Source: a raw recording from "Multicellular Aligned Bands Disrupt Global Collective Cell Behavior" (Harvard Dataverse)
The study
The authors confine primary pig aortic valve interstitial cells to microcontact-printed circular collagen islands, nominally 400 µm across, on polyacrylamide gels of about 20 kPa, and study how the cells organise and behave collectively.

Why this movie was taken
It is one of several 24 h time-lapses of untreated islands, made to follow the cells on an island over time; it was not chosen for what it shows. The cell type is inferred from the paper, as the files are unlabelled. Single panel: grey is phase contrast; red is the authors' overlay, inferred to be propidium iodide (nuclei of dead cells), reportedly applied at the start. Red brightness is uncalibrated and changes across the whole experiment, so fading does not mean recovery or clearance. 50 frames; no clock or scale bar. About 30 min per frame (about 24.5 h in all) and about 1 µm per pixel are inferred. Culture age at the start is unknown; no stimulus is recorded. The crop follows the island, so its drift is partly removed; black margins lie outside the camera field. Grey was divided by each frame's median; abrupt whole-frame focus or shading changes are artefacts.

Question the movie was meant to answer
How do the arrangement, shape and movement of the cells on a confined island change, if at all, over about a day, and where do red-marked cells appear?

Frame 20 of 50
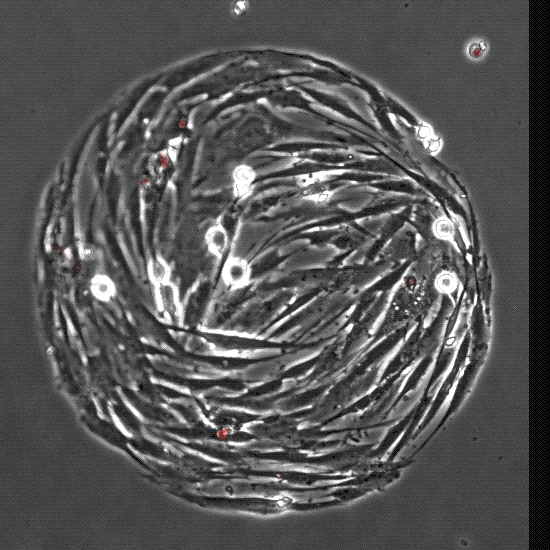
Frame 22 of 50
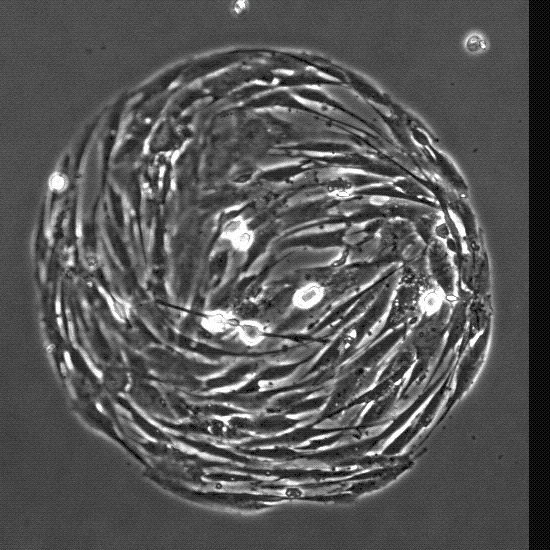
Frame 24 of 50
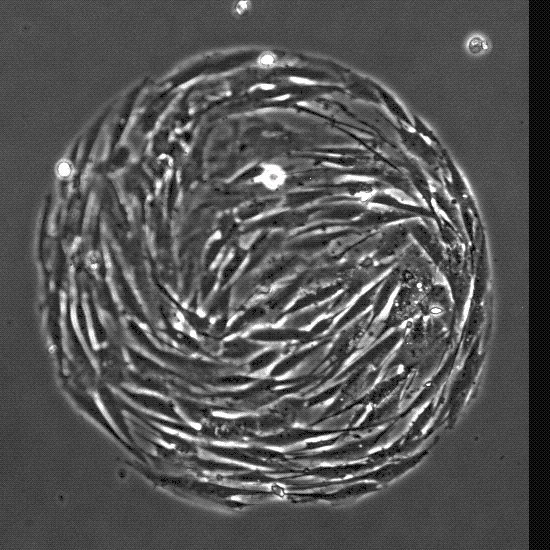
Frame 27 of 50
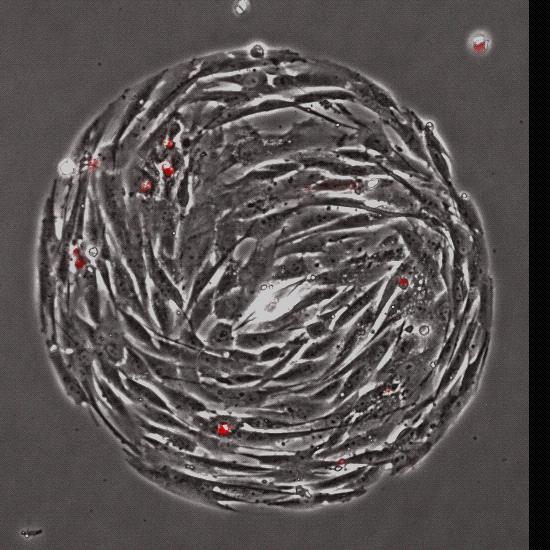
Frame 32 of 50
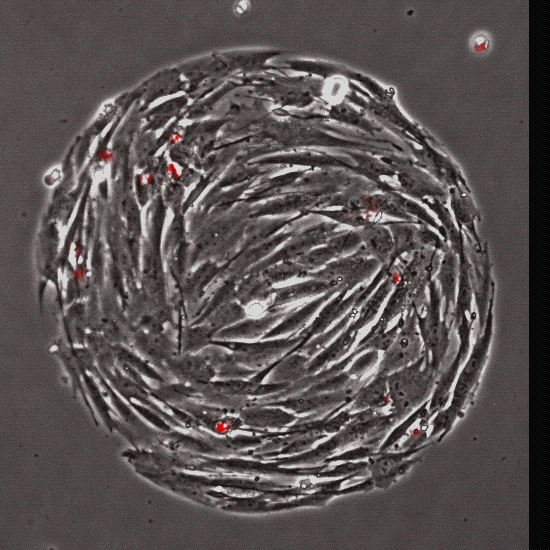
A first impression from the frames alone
Living cells stream clockwise for hours through an alignment pattern that does not turn with them. Frames show persistent clockwise creep on the left and top while the oblique band keeps nearly the same direction and both turns persist. The inner core at times slips the other way. Rim-aligned elongated cells in a disc are expected to hold two half-integer defects, but a rotating sheet would be expected to carry the defect axis round. A fixed axis means cells must reorient as they pass, or the ring must shear past a stationary core. Other untreated islands reportedly lack this bias, so the flow may not be needed to make the pattern. A local anchor, such as uneven adhesion or dead bodies at the turns, is a guess.

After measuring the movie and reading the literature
Cells drift clockwise; alignment pattern does not follow
On one of four printed discs of heart-valve cells, two-way traffic had a small net clockwise bias (about 8–14 degrees in the outer part over about 15 inferred hours) while the pattern of cell alignment did not turn clockwise with it; how single cells manage this was not seen.

No single cell was followed through a turn, because live nuclei are unlabelled; how cells pass the turns is therefore untested. The combination described, a ring drifting clockwise while the pattern does not, was found in this island and in none of three others.

Valve cells on this disc lie along the rim outside and in an oblique band inside, joined by two sharp turns. The first reader saw living cells creeping clockwise through this arrangement without turning it. Both halves hold here, but the flow is weaker and more mixed than described.

Flow was measured by matching small image blocks; imposed rotations were followed and the image did not rotate. From frame 20 to 50 the outer part drifted clockwise by about 8–14 degrees, in 30 of 30 frame pairs with finer blocks. It is a bias in two-way traffic: about half the vectors go clockwise and a third go back. Most is on the left and top, 14 degrees against 2.5 on the right and bottom. One dead body was carried clockwise while another first moved anticlockwise. The drift begins before frame 20. Overlapping cells and block averaging make its exact size uncertain.

The two turns are +1/2 defects, found in 50 of 50 frames. The inner pattern rotated by -1 degree between frames 21 and 50, where test rotations of 12 degrees were recovered to within 2. The line joining the defects drifted about 9 degrees anticlockwise. The two measures agree that the pattern was not carried clockwise, not on whether it turned back. Measured from frame 2 it wandered up to 9 degrees clockwise and returned, so it is slow, not fixed.

All three other islands kept their pattern within about 5 degrees over those frames. One flowed clockwise, one reversed, one was nearly still. In the clockwise one the pattern turned the same way by less, and in the reversing one the early pattern turn matched the flow. Some coupling is therefore possible.

The simplest account is two-way movement along a shared alignment with a modest clockwise surplus. Movement lies mostly along the alignment, although block matching exaggerates this. A dead-body anchor is weak: only one turn had a body near it among those checked. Cell-made matrix could hold the pattern, as in myoblasts, but was not imaged.

Two such defects in a disc are known, and so is flow at stationary defects (nearest). What is left as new is the comparison of ring drift with defect axis in one disc. The source paper could not be opened, so it may already describe this.

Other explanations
1. Whole-sheet rotation carrying the defects: about 5% for this island. The pattern did not turn clockwise, but the contrast is only about 10–20 deg. Partial, lagging coupling of pattern to flow is not excluded in general: islands 1-2 and 3-1 show same-sense turning.
2. Ring shears past a stationary core: about 25% as part of the account. For: ring and core differ in angular velocity. Against: cw flow of about 8 deg also occurs at r = 90–150 px.
3. Local anchor at the turns (dead bodies, uneven adhesion): about 10%. A red body was 24–44 px from the right turn in 4 of 4 frames checked; of the two bodies checked, the nearer was 70–120 px from the left turn. With about 11 bodies, one within 40 px of a given turn is expected about a third of the time by chance (my estimate). Adhesion is not recorded.
4. Cell-made matrix holding the pattern: about 25%, compatible with the main account, untested here; reported in myoblasts.
5. Drift or image rotation making the flow: under 3%. Averaging effects: phase contrast projects overlapping cells into one plane, each block mixes counter-moving cells, and matching cannot follow shifts beyond 10–12 px per frame; these can understate speeds and set the size of the net bias, and smoothing over 20–26 px can hide small pattern changes. They are unlikely to create a one-signed ring average in 30 of 30 frame pairs.
6. Intrinsic clockwise handedness: about 5%; the sign is not shared across the 4 islands.

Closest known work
PMC10019763 (opened at passages), nearest: C2C12 sheets in which a subpopulation of +1/2 defects is stationary because of cell-made matrix while cells keep flowing, with finite velocity in the head and zero in the tail. Same: living cells flow at a defect that does not move. Different: myoblasts, no disc, leads to bilayers. Left as new: only the comparison of net ring drift with the two-defect axis in a disc of valve cells, in one island.
PMC8767198 (opened at passages): summarises Duclos et al. 2017, exactly two +1/2 defects when spindle cells are cultured in a disc, positions explained by elastic energy. Different: static alignment, no circulation against axis.
PMC13594122 (opened at passages): some myoblast defects persist in place through the experiment, stabilised by matrix, while cells keep moving. Different: no disc, no circulation.
PMC8478414 (opened at passages): fibroblasts on printed discs; circumferential alignment of 3T3 at 24 and 48 h. Different: no defect axis or net rotation in the passages read.
PMC9120158 (search summary only): antiparallel endothelial streams on grooves; shares two-way streaming only.
Duclos 2017 and Kawaguchi 2017 were not found in the open collection, so what they say on motion was not checked.

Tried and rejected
Circle fits to the island edge: too noisy for registration, and failed on some frames of other movies; hand-set centres and debris registration used instead. Polar kymographs: streaks bend both ways but are too dense to score cell by cell. Red bodies as flow tracers: only a few move, in opposite directions, and several stay nearly put. Flow-carried prediction of the pattern: favours an unmoved pattern in 4 of 4 islands, including the one with almost no circulation, so only weak evidence. Defect tracking in island 1-2 often failed near the edge, and island 8-1 showed extra +1/2 and -1/2 defects, so whole-pattern rotation was used for them.

